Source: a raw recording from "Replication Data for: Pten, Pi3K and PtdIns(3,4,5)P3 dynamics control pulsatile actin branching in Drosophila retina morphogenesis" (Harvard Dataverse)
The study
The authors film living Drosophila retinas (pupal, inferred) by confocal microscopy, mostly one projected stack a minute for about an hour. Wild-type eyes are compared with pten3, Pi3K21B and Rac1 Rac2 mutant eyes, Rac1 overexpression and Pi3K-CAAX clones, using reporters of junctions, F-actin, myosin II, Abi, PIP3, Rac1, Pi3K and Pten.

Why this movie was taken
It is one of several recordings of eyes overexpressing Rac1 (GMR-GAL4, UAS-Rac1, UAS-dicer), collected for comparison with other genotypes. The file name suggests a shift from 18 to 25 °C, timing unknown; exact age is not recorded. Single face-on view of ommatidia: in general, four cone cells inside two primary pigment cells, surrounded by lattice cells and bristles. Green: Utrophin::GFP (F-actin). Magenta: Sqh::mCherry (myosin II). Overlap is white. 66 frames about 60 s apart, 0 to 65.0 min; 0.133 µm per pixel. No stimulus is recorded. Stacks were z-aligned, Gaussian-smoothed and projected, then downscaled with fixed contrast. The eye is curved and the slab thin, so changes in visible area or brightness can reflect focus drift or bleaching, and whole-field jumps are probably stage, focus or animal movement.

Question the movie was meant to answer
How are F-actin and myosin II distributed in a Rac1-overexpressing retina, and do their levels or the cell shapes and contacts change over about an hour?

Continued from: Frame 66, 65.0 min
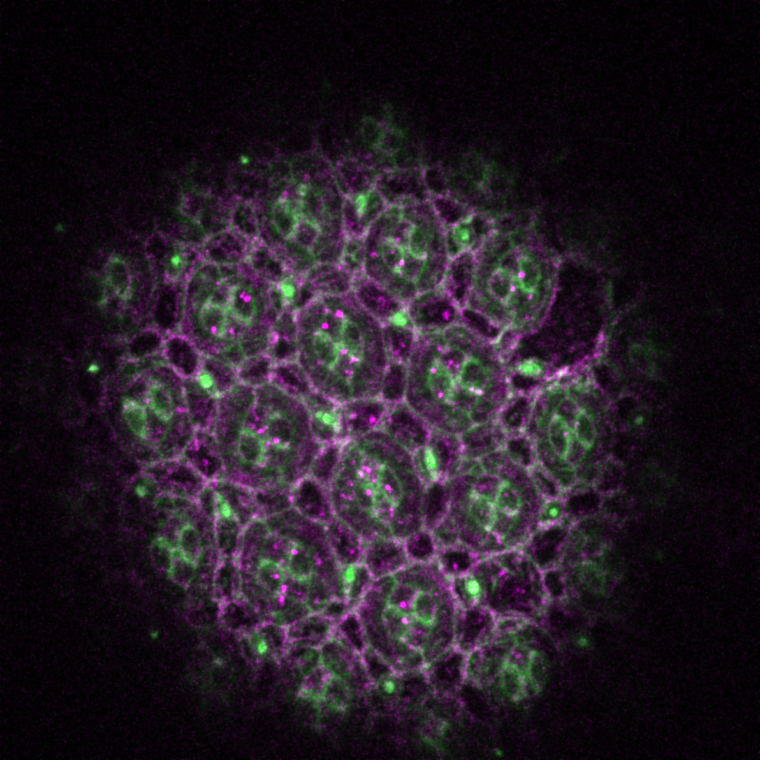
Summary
The retina is an epithelial sheet in which cone and primary pigment cells form stable ommatidia, while the lattice cells between them change shape. In other work, Rac1-driven branched actin expands lattice contacts and myosin II contracts them. Here, lattice cells fluctuated out of step: one dark cell shrank from about 27 µm² at 2 min to 18 at 9, regrew to 25 at 15–16 and was 18 again by 19–22. No neighbour exchange was clear, and the lattice stayed disordered.

The main event was the stepwise growth of one weakly labelled lattice cell. Its border with a dark neighbour disappeared at 15–16 min, and its border with a second one at 52–54 min; neither border returned. Its area rose from about 20 µm² to 34 after the first loss, to about 50 by 24–34, and from 53 to 64 in the second step, ending above 70. F-actin foci sat on or beside both contacts beforehand (9–14, and 28–34 and 41–49 min), and myosin II gathered at their flanks as they failed. This looks like cell fusion but is not proven. The 37 min jump moved the whole sheet, so it was probably stage or animal movement.

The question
The movie answers this partly. F-actin is strongest in bristle-associated spots and cone cell clusters. F-actin and myosin II overlap along lattice borders, while myosin II also spreads through primary and lattice cells and forms mobile puncta (0, 22, 65 min). In the centre of the eye, junctional signal falls by only about 6% for F-actin and 11% for myosin II over the hour, with a larger fall away from junctions, so there is no sustained gain; bleaching and focus could explain the decline. Lattice shapes change reversibly (2, 9, 15, 22 min), the cell between two central ommatidia roughly doubles its apical area, and two contacts of the large cell are lost. Tilt and focus drift limit comparisons of brightness and area, and individual contact lengths were not measured. Attributing any of this to Rac1 needs age-matched wild type.

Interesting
1. Two neighbours merge into one large cell, each border vanishing within about two minutes. In wounded pupal epithelium, such border breakdown is cell fusion [PMC13597085]. The lost borders and growth are fairly certain, fusion is moderately likely, and junction breakdown or a neighbour leaving the plane are alternatives. Full-depth stacks with membrane, nuclear and caspase markers, and cytoplasmic GFP in single cells, would separate these.

2. F-actin foci form on this cell's contacts before they open, but a third contact with a strong focus (46–48 min) stayed closed. Rac, SCAR and Arp2/3 build the F-actin focus in myoblast fusion [PMC4546610], so excess Rac1 could promote something similar here, although these spots might be bristle structures. Confidence is low, since this is one tilting cell. Imaging Abi with F-actin, and reducing SCAR or Arp2/3, would test it.

3. Sqh::mCherry puncta regroup within minutes with little matching F-actin, over cone cells and inside lattice cells. They are probably vesicle cargo or mCherry aggregates; their mobility is clear, their identity is not. Sqh::GFP, phospho-myosin staining and lysosome markers would help, alongside eyes without UAS-Rac1.

